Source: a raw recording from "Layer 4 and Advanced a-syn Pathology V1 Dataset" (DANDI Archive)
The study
Mouse primary visual cortex (V1) was injected with alpha-synuclein preformed fibrils, which seed Lewy-like aggregates, and neuronal calcium was imaged there in living mice months later. The files do not say whether a given mouse received fibrils or was a control.

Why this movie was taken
It is one of many runs collected to follow layer 4 activity 3-6 months after injection. This is Scnn1a-Cre:GCaMP8s mouse 1152 at 5 months, in a visual stimulation run labelled DG (read as drifting gratings); stimulus times are not stored. GCaMP8s, mainly in layer 4 excitatory neurons, brightens when they fire; it does not label aggregates. Left: two-photon fluorescence, fixed contrast. Right: same field, dF/F against each pixel's 30th percentile in this clip, 0% (black) to +80% (white); fine speckle is noise and embossed edges are tissue motion. The clip covers 59.6 s (raw frames 284-883 of 1500, 10 Hz), with 4 raw frames averaged per movie frame (0.4 s), so fast events are blurred. Frames were rigidly aligned and smoothed; bleaching was not corrected. Scale is unknown and orientation may be rotated or mirrored.

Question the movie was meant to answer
Which cells in this field change fluorescence during the run, when, and are any changes shared between cells?

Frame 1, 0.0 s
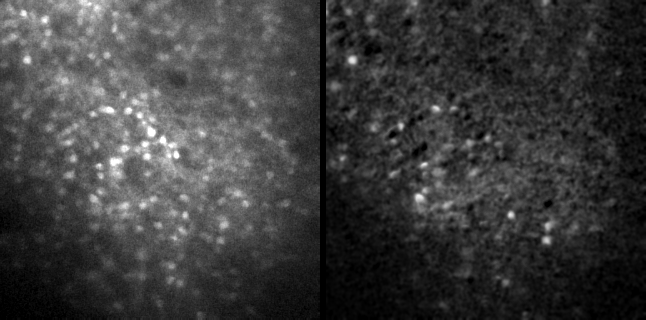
This is a patch of mouse primary visual cortex, where layer 4 excitatory neurons receive visual input from the thalamus, amplify it through recurrent connections under fast inhibition, and pass it mainly to layer 2/3. Spikes open voltage-gated calcium channels, and GCaMP8s in these cells brightens as calcium enters, then dims as pumps and buffers clear it. The run, read as drifting gratings, asks which neurons respond and whether they do so together. In other work, seeded alpha-synuclein aggregates disturb synapses and excitability, but aggregates are unlabelled here and this mouse's treatment is not given.

At the start the somata are sparsely active. Dozens of small round somata are visible, crowded in a central cluster, but their steady brightness mixes resting calcium, indicator level and focus, so it does not measure firing. Against their own baselines only a few stand out strongly: a cell on the cluster's edge, a separate one beyond it, a close pair farther out, and another distant from all of these. They probably fired recently, and one frame cannot show whether they share a drive. The surrounding neuropil is also raised, by roughly 10-25% over its baseline across most of the field, which could reflect shared axonal and dendritic activity. Paired light and dark edges inside the cluster reflect tissue displacement rather than calcium, so weak somata there are uncertain.

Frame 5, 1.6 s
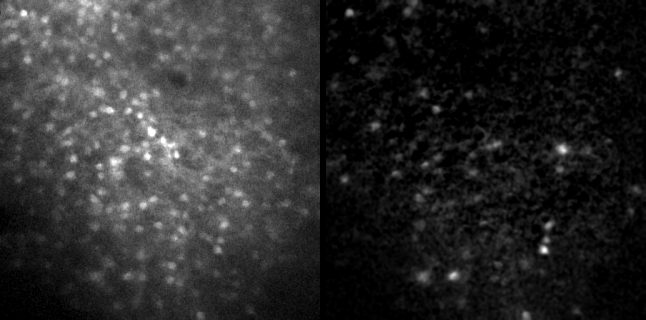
Activity passes between individual cells rather than rising across the whole population. The distant cell and the separate one lose nearly half their signal within 0.4 s and keep sinking to 1.6 s, as expected if a brief burst ends and calcium is cleared. The cluster-edge cell dims over a similar time, and the close pair stays bright through about 1.2 s, which probably means continued or repeated firing.

At 1.2 s a previously quiet cell on the far side of the cluster brightens abruptly, and so does one of two neighbours well beyond the cluster. Both remain bright at 1.6 s. A third cell beside the close pair also switches on, becoming the brightest of the trio as the pair weakens. These onsets fall within about one movie frame, so a shared input is possible, but one coincidence cannot separate that from chance.

The neuropil signal drops broadly at 1.6 s, suggesting less shared synaptic and axonal activity, though a small focus shift could also cause it.

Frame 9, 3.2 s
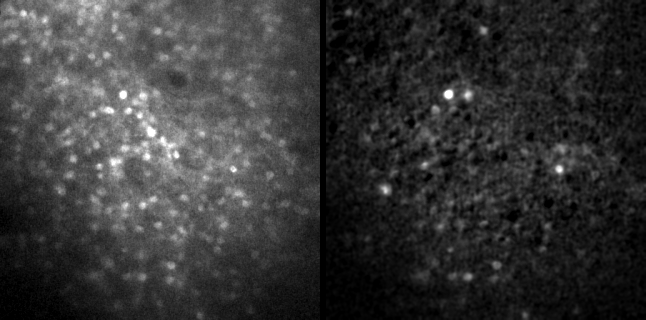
Firing moves to a new set of neurons, and one of them holds its calcium high. At 2.0 s a cell on the cluster's edge switches on within one movie frame, together with one on the opposite flank and a weaker, distant one. The first stays at or near the display ceiling through 3.2 s. Known GCaMP8s decay is much faster than this, so it probably keeps firing under maintained input. The flank cell also persists, while the distant one soon weakens. Their shared onset could reflect common drive, but without stimulus times chance remains possible.

Earlier active cells decline: the trio falls to less than half its peak by 2.4 s and is faint by 2.8 s, and the far-side cell fades more gradually. Beside the fading neighbours beyond the cluster, another cell peaks at about 2.8 s, then dims.

At 3.2 s two more cells brighten, one beside the sustained cell and one near the faded far-side cell. The neuropil also rises, but soma-sized dark spots appear with it, so tissue movement probably contributes to that broad change.

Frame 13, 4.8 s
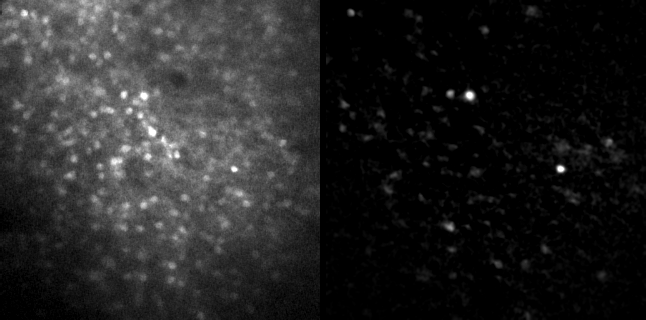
Two neighbouring neurons overlap before one outlasts the other, and two separated cells now hold high calcium together. The earlier sustained cell stays near the display ceiling to 3.6 s, then dims stepwise but is still clearly active at 4.8 s. The cell beside it reaches the ceiling at 3.6 s and stays there through 4.8 s. The newcomer on the far side follows the same course, so these two separated cells share both onset and plateau. A common visual drive would explain this, but one pairing cannot rule out chance. The neighbours are active together for over a second, so this is not a clean exchange. In mouse V1, adjacent cells often prefer different stimuli, although similar tuning is weakly clustered over tens of micrometres in layer 2/3 (PMC4974656).

The first cell's gradual decline probably reflects tapering firing as well as calcium clearance. The flank cell also fades nearly to baseline. Weaker signals appear at 4.4 s in a cell beyond the far side and another below the cluster.

At 4.8 s the neuropil drops abruptly almost everywhere while the two active somata stay bright. Shared input may have fallen, though a small focus shift remains possible.

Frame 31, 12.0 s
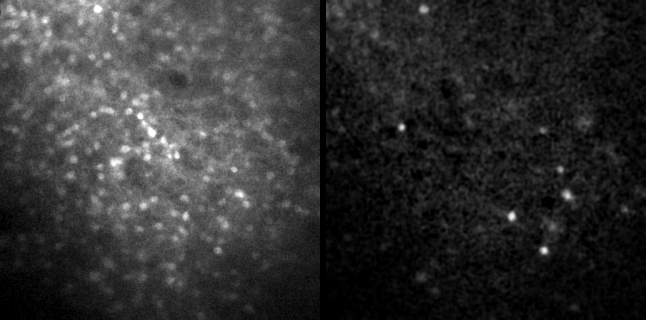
The active set turns over slowly, and the two cells that had shared an onset and plateau stay linked for a while before they part. Both sag to about 6.4 s, and both partly recover at 7.2-8.0 s as the neuropil rises with them. The cluster-edge cell then tapers to near baseline by 12.0 s, while the far-side cell weakens without going silent. Their joint dip and recovery are compatible with shared input, and their later divergence argues against one common drive throughout. Both decline far more slowly than GCaMP8s clears, so firing probably tapers through adaptation or waning input.

A neighbour of the far-side cell switches on by 7.2 s and stays active to 12.0 s, so here adjacent cells overlap rather than alternate. Below the cluster, one neuron brightens at 9.6 s. At 11.2 s a second one jumps to the display ceiling, in step with a flank cell that has been rising unevenly since 10.4 s, and a small cell above the far side flashes at 11.6 s. This loosely shared onset could mark a new input or chance. A distant cell also becomes bright by 12.0 s.

The neuropil sinks to its low near 5.6 s and rises broadly by 12.0 s. The tissue is steady at 12.0 s, so displacement does not explain that rise; shared input could, although a small overall brightness change is hard to exclude.

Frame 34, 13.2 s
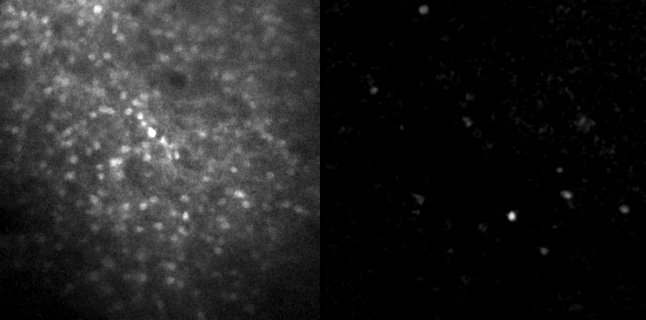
The two neurons below the cluster, recruited in sequence, now part ways. The first climbs back to the display ceiling by 12.4 s and holds it through 13.2 s, so it probably keeps firing. The second loses about a third of its signal at 12.4 s and is low by 12.8-13.2 s, as expected if its burst ends but sparse firing continues. The far-side cell and its neighbour taper together, while the distant cell stays active.

At 12.4 s three other cells brighten: one beyond the flank, one on the cluster's lower edge and one far out past the far side. The first two weaken by 13.2 s but the third persists, so their near-common onset does not lead to a shared time course.

The flank cell fades stepwise to almost nothing. It stays compact and in place while the tissue is steady, so this is more likely the end of a burst, with calcium clearing, than tissue settling back. The neuropil falls in steps to below baseline nearly everywhere by 13.2 s, which waning shared input could explain.

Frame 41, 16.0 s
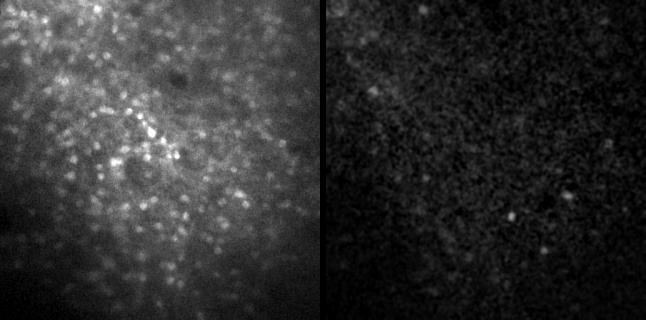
The two neurons below the cluster trade places again, briefly. The first strengthens to a peak at 14.4-14.8 s, then falls from 15.2 s to a modest level by 16.0 s. After some six seconds of activity its firing has probably slowed, through adaptation or loss of input. The second nearly falls silent by 14.0 s, recovers by 15.2 s while its partner is still strong, then dims too. This relapse looks like renewed firing, because clearance alone can only lower calcium.

Elsewhere, the cell far out past the far side fades out by 15.2 s. The far-side cell is now almost silent, while its neighbour persists weakly. On the opposite flank a small cell switches on by 14.4 s and later weakens, and an outer one, lost at 14.0 s, returns by 15.6 s. These times stay staggered between cells.

The neuropil rises at 14.4 s, mostly on one side of the field, drops at 14.8 s and rises again by 16.0 s. Somata stay sharp and in place, so this patchy swing more likely reflects shared synaptic and axonal input than focus shifts.

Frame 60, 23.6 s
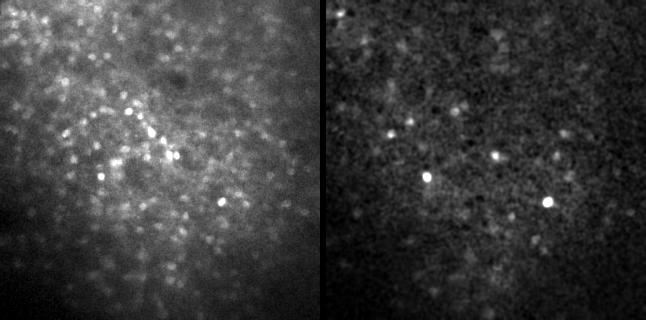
The active set turns over again, and the new rises partly overlap between cells. A neuron on the cluster's edge, barely above baseline at 16.0 s, switches on by 17.2 s and reaches the display ceiling at 18.4 s. It weakens by 20.0 s, then climbs back to the ceiling by 23.6 s, so it probably fires in at least two bouts.

As that second climb begins, two touching somata across the cluster switch on together at 20.4 s, within one movie frame. One remains clearly active to 23.6 s while the other fades by about 21.6 s. A separate cell beyond them, faint at 20.0 s, reaches the ceiling at 23.2-23.6 s. Shared drive could link these rises, but their different courses argue against a single common response. A neuron below the cluster, lost after 16.0 s, returns at 22.4 s and has weakened by 23.6 s without going silent.

The neuropil fluctuates at low levels from 20.0 to 22.4 s, then rises field-wide at 23.2-23.6 s as several flank cells switch on. Somata stay sharp, and many of the dark spots sit on silent cells that share less of the rise, so shared input explains it better than a focus shift.

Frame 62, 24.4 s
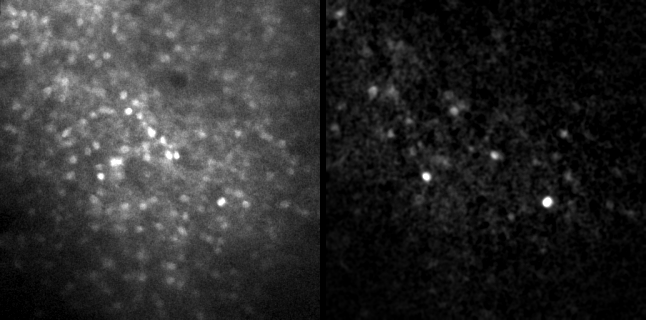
Two neurons keep their high calcium while the activity around them subsides. The cluster-edge cell and the separate cell across the cluster both stay at the display ceiling through 24.4 s, although the edge cell's bright area shrinks slightly. They probably keep firing, since GCaMP8s would otherwise dim noticeably within 0.8 s. Their shared plateau is compatible with common drive, but the edge cell began climbing earlier, and saturation hides differences at their peaks.

The active member of the touching pair dims stepwise without going silent, as expected if its firing tapers. Two smaller cells on the cluster's opposite flank fade over the same two steps, while a faint cell beyond them appears only at 24.4 s, too briefly to count as a clear response.

The neuropil also falls in steps over most of the field. The weak somata fade with it while the tissue stays in place and in focus, so waning shared input probably explains both.

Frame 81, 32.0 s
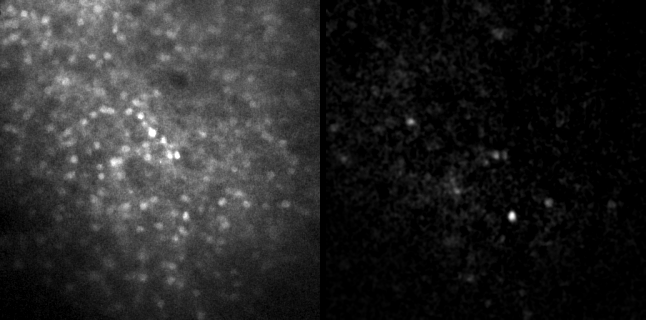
The two neurons that shared a plateau at 24.4 s now part ways, weakening the case for one common drive. The cluster-edge cell dims by 25.6 s and is silent by 30.8 s, as expected if firing tapers off. The separate cell falls to a lower level by 26.4-27.6 s, returns to the ceiling at 28.8-29.2 s and fades by 32.0 s. That rebound requires renewed calcium entry.

After a low at 26.0 s the neuropil jumps by about 16% at 26.4 s, and a neuron below the cluster switches on with it, reaching the ceiling by 26.8 s. A shared input arriving on the network would explain this joint onset, although a brightness change could add to the field-wide part.

The active member of the touching pair peaks with the separate cell at 28.8-29.2 s and weakens by 32.0 s, so these two share a rise and a decline. The neuron below the cluster does the opposite: it sinks to its low near 30.0 s and is strong again by 31.6-32.0 s. Different stimulus preferences could explain this opposition. The neuropil and a small upper cell drop from 29.2 s, but the separate cell had already risen at 28.8 s while the neuropil was high, so the rebound does not depend on a focus change.

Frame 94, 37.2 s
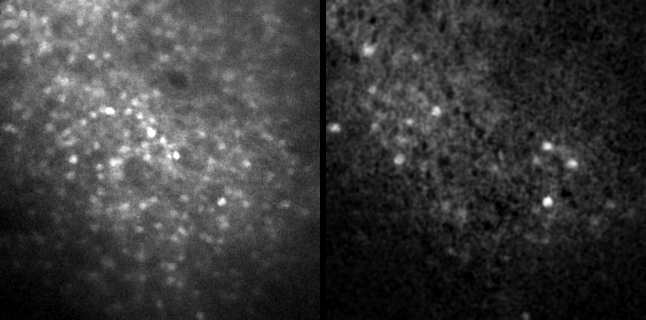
Activity moves from one neuron to another that has been active before, while the rest of the network stays sparse. The neuron below the cluster holds near-ceiling calcium through 34.8 s, dims by 35.6 s and is nearly silent by 36.8 s. The separate cell, quiet since about 33 s, strengthens again from 35.6-36.0 s and reaches the ceiling by 37.2 s, a second bout in the same soma. Changing stimulus preference could explain the exchange, but so could independent bouts, since these two cells were active together earlier. Inside the cluster, one cell rises at 34.4 s and fades over about 2 s, which is slow for clearance alone, so firing probably tapers. Another small cell holds a modest signal to 36.4 s. A touching pair flares at 32.8 s, but a dark band alongside it suggests movement contributes.

At 37.2 s about ten scattered somata brighten together with the neuropil, whose rise is strongest on one side of the field, the strongest apparent synchrony of this interval. Arousal or shared visual drive could produce that, yet many somata lose contrast and dark spots appear, so tissue movement probably contributes. The returning separate cell and, more weakly, a flank cell were already rising beforehand, making their responses the most secure.

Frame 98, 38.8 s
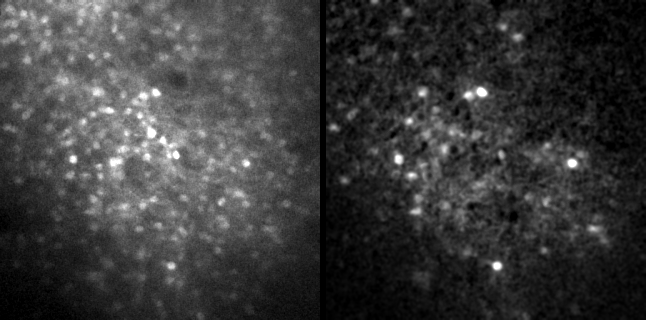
Firing spreads through a sizeable, dispersed group of neurons, with a far larger shared onset than in the preceding seconds. At 38.0 s a cell on the cluster's edge jumps to the display ceiling within one movie frame, together with one well below the cluster. Two somata on opposite flanks, already bright at 37.2 s, intensify to the ceiling at the same time, and all four stay bright through 38.8 s. About ten weaker somata rise in the same movie frame, and by 38.8 s roughly 20 of 120 followed cells are active, against about three before 37 s. A newly arriving visual drive or arousal would explain this, though stimulus times are missing. Because the two flank cells kept or gained strength even as the neuropil fell at 37.6 s, their earlier brightening was probably real firing rather than only a focus shift.

The separate cell declines from 37.6 s to a modest level by 38.8 s, so its bout is probably tapering, and a cell inside the cluster fades later. A soma next to the edge cell builds from 38.0 s and is bright by 38.8 s.

The neuropil rises at 38.0 s, most strongly over the cluster, consistent with shared synaptic and axonal activity, but streaks and dark spots show that movement contributes, so the weakest new somata are uncertain.

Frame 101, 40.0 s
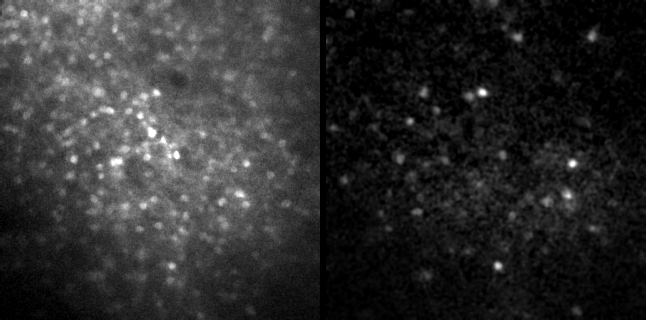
The four cells that shared a plateau now separate, so their common onset does not lead to a common time course. One flank cell dims stepwise from 38.8 s and is weak by 40.0 s, as expected if its firing tapers off. The other flank cell, the cluster-edge cell and the one well below the cluster stay strong, easing only slightly by 40.0 s, so they probably keep firing. The late joiner beside the edge cell holds to 39.2 s, then fades while its neighbour persists. A common drive could still have started the group, with adaptation or tuning setting each cell's duration.

Below the persistent flank cell, another neuron begins to rise at 39.6 s and is clearly active at 40.0 s. A distant cell appears only at 40.0 s, too briefly to judge.

The neuropil falls in steps to near baseline, consistent with waning shared synaptic and axonal activity. The streaks and dark spots subside with it, so the tissue settling probably contributes, perhaps also to the dimming of weaker somata.

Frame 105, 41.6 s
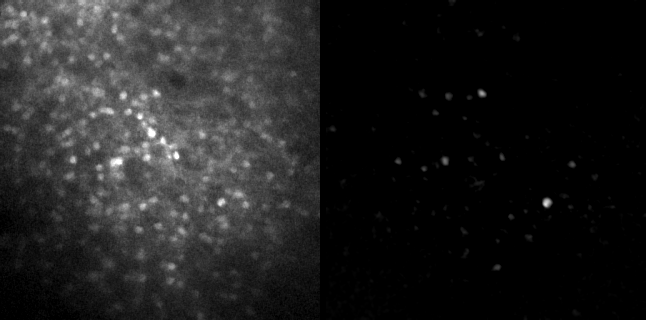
Firing passes between neighbours again. The neuron that was rising below the flank cell at 40.0 s weakens at once, while the cell beside it jumps to near the display ceiling by 40.4 s and is still the brightest cell at 41.6 s, so it probably keeps firing. Different stimulus preferences could explain the exchange, but one swap could be chance.

A neuron inside the cluster switches on in the same movie frame, then dims from 41.2 s. The two share an onset but not a duration, as in the earlier group. A third cell, near the cluster-edge neuron, peaks later at 40.8 s and fades.

The earlier group winds down at different rates: the flank cell drops by 40.4 s, the cell well below the cluster declines stepwise, and the cluster-edge neuron lasts longest.

The neuropil rises around the lower cluster at 40.4 s and falls to below display baseline by 41.2 s. Shared input may have waned, but streaks at 40.8 s point to movement, which could also exaggerate the dimming of weak somata.

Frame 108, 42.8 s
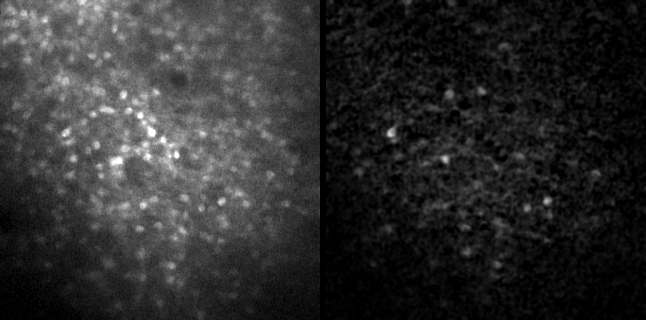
The previously active neurons wind down, then a new cell switches on as the whole field brightens. The dominant neuron dims stepwise from 41.6 s but is still clearly active at 42.8 s. That decline is slow for GCaMP8s clearance alone, so its firing is probably tapering. A neuron on the cluster's upper edge fades in parallel, while one inside the cluster weakens to 42.4 s and then brightens again.

At 42.8 s a cell on the cluster's flank, undetected at 42.4 s, jumps to become the brightest in the field, and its soma also stands out more in the raw fluorescence. A fainter neighbour of the dominant neuron appears in the same movie frame.

The neuropil starts to rise patchily at 42.4 s and is up across the field by 42.8 s. Arousal or a new visual drive could raise shared synaptic and axonal activity. However, soma-sized dark spots and the newcomer's crescent-shaped signal, with a dark patch beside it, suggest tissue movement contributes, so this joint onset is provisional.

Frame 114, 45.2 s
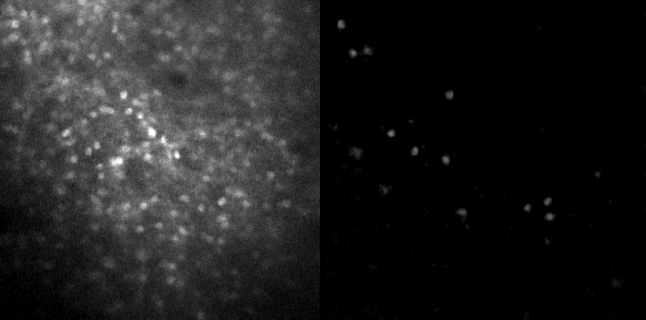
The population passes through a loosely shared burst, then its members separate. The flank newcomer's crescent becomes a compact soma at the display ceiling by 43.2 s and stays bright to 44.0 s, so its onset now looks like real firing. As the neuropil peaks, its neighbour, a lower-cluster cell and an isolated cell across the cluster join at 43.2 s. The isolated cell peaks at 43.6 s and fades by 44.8 s, as expected after a brief burst, while the lower-cluster cell declines more slowly. Common visual drive or arousal could start this group, with tuning and adaptation setting each duration.

Other recruitment is staggered: three distant somata beyond the cluster appear successively from 44.0 s, and a cell between the flank and inner-cluster neurons climbs to 44.8 s. A second neighbour of the formerly dominant neuron also strengthens by 44.0 s.

By 45.2 s the neuropil drops about 12% within one movie frame, to below baseline field-wide, and active somata dim with it. Resting somata keep their position and lose only about half that fraction of their contrast, so dimmer illumination alone cannot explain the drop, and blurring would leave the diffuse neuropil level largely unchanged. Waning shared input is the likelier cause, and several active somata remain above baseline as it falls.

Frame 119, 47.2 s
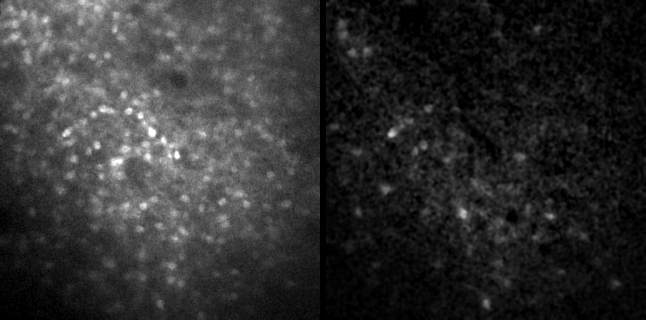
Most of the previous burst ends, and a smaller set of neurons climbs out of the quiet. By 46.0 s the cell on the cluster's upper edge and the trio beyond its lower side have nearly faded, as expected when firing stops and calcium clears. Two of the trio partly recover at 46.4 s as the neuropil also lifts a little, so weak shared input may be returning. The tissue stays in place, which argues against movement as the cause.

Recruitment is staggered. A small soma near the outer flank appears at 46.0 s, while the flank cell beside it rebrightens only at 46.8 s and is among the brightest by 47.2 s. Inside the cluster, a cell switches on at 46.8 s beside a fading neighbour, another local exchange. These rises precede the broad one, so renewed firing is likely.

At 47.2 s the neuropil rises field-wide, the lower-cluster cell strengthens and a distant soma appears. Arousal or visual drive could explain this. The field-wide rise comes without measurable displacement, and silent somata that share less of it stand out as dark spots, so these later rises are probably real although each has only one movie frame behind it.

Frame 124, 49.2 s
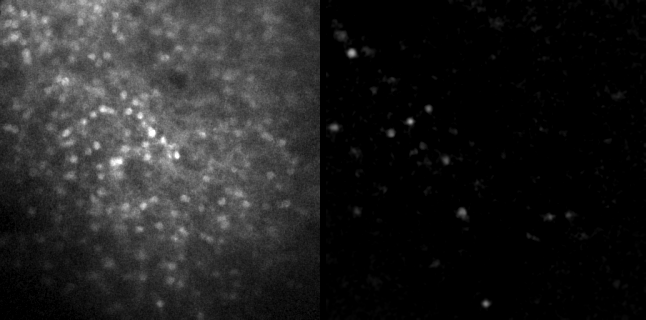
Firing builds in a staggered but overlapping way along three neurons on the cluster's rim. The flank cell stays strong through 48.4 s and tapers from 48.8 s, while the upper-edge cell climbs from 48.0 s to near the display ceiling at 48.4 s and soon weakens. The cell between them switches on only at 48.8 s, when all three are active, and is the brightest of the three by 49.2 s. Different tuning could stagger neighbours like this, but the order does not show that one excites the next.

A distant cell beyond the cluster's upper side reaches the ceiling with the upper-edge cell at 48.4 s but holds longer. The distant soma that appeared at 47.2 s brightens further by 47.6 s and holds to 48.0 s, so its onset now looks like real firing. The lower-cluster cell remains active, probably through continued spiking.

At 49.2 s the neuropil falls by about 10% within one movie frame, to below baseline across the field. As at 45.2 s, resting somata stay in place and lose only about half that fraction of their contrast, so waning input is likelier than a dimming or focus change alone. Several active somata dim too, but the middle rim cell holds most of its signal, supporting ongoing firing.

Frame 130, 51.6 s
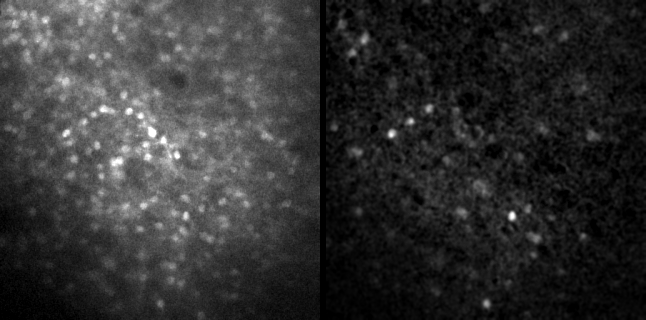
The network comes out of a quiet spell with renewed bouts in cells that have fired before. A neuron beyond the cluster's lower side rises from 50.4-50.8 s, reaches the display ceiling by 51.2 s and holds it. Its position matches the neuron below the cluster that was active for seconds earlier in the run, so this is another bout rather than a new recruit, and its soma also brightens clearly in the raw fluorescence. The flank rim cell dims to 50.0-50.4 s, then rebounds alongside it. These separated cells may share visual drive, but stimulus times are missing.

The middle rim cell stays active throughout and the upper-edge cell recovers, so the three rim cells overlap again. The upper distant cell weakens after 50.4 s as its neighbour brightens, another local exchange.

The neuropil stays low to 50.0 s, then climbs stepwise to 51.6 s. Shared input or arousal could do this. The tissue is steady and dark spots fall mostly where somata do not share the rise, so movement is not needed to explain it, but the fainter new somata and a diffuse patch below the cluster remain uncertain.

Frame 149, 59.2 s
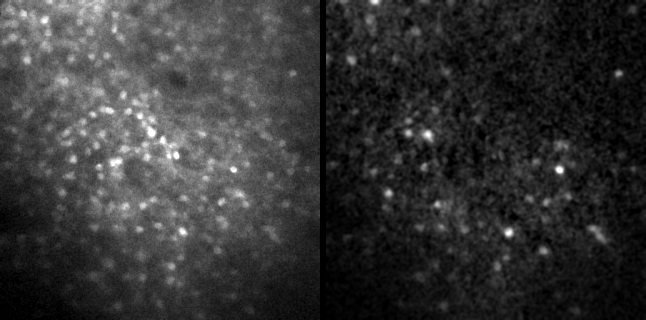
Firing passes through several groups of neurons in turn. The strong lower-side cell fades by 52.8 s as the neuropil falls. One member of a close pair, already modestly active then, reaches the display ceiling by 53.6-54.0 s, joined at 54.0 s by its neighbour, with a lower-cluster cell peaking alongside them. This member is the same soma as the separate cell that fired earlier in the run. Its neighbour and the lower-cluster cell dim by 55.2 s, while it stays near the ceiling through 56.8 s, probably through continued firing, and tapers by 59.2 s. Because it stays bright as the neuropil falls again, a field-wide focus or illumination change cannot explain its plateau.

At 55.2 s about a dozen scattered somata brighten briefly together. At 57.2 s a different lower-side cell jumps to the ceiling within one movie frame, with two lower-cluster cells that fade sooner; it persists to 59.2 s. At 58.0-58.4 s another shared onset follows: a cell above the pair, active at 55.2 s and weak afterwards, climbs again and is bright to 59.2 s, and an inner-cluster cell reaches the ceiling at 58.4 s. Visual drive or arousal could start such groups. Streaks and dark patches show movement at 55.2 and 57.2-57.6 s, so the fainter changes are uncertain.

Across the clip, sparse turnover dominates. Shared onsets recur, but differing durations and missing stimulus times leave common drive unproven.

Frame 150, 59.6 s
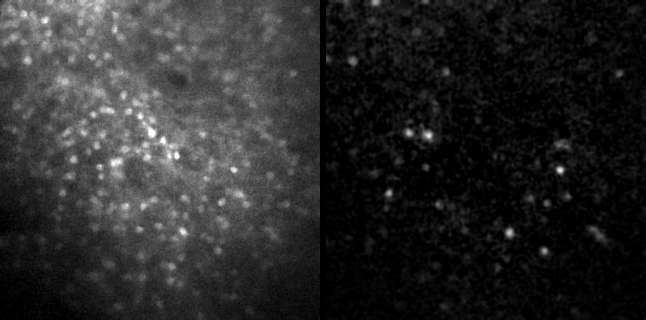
A few neurons stay active as the population signal falls away. The neuropil drops by about 7% across the field within 0.4 s, and many faint somata dim with it. Waning synaptic and axonal input could explain this, but resting somata lose nearly the same fraction, so a small overall brightness change cannot be excluded here.

The inner-cluster cell stays bright, and the cell above the former pair dims but remains strong, so both probably keep firing. The persistent lower-side cell dims further, as expected if its firing tapers, although the field-wide loss may exaggerate this.

The clearest evidence of continuing activity comes from cells that hold their level against the fall: the inner-cluster cell's neighbour, and a second lower-side soma beyond the dimming one. A uniform loss would have lowered them too, so local firing is likely, although neither clearly gains in absolute terms. The clip ends before showing whether these neighbours share a lasting response.

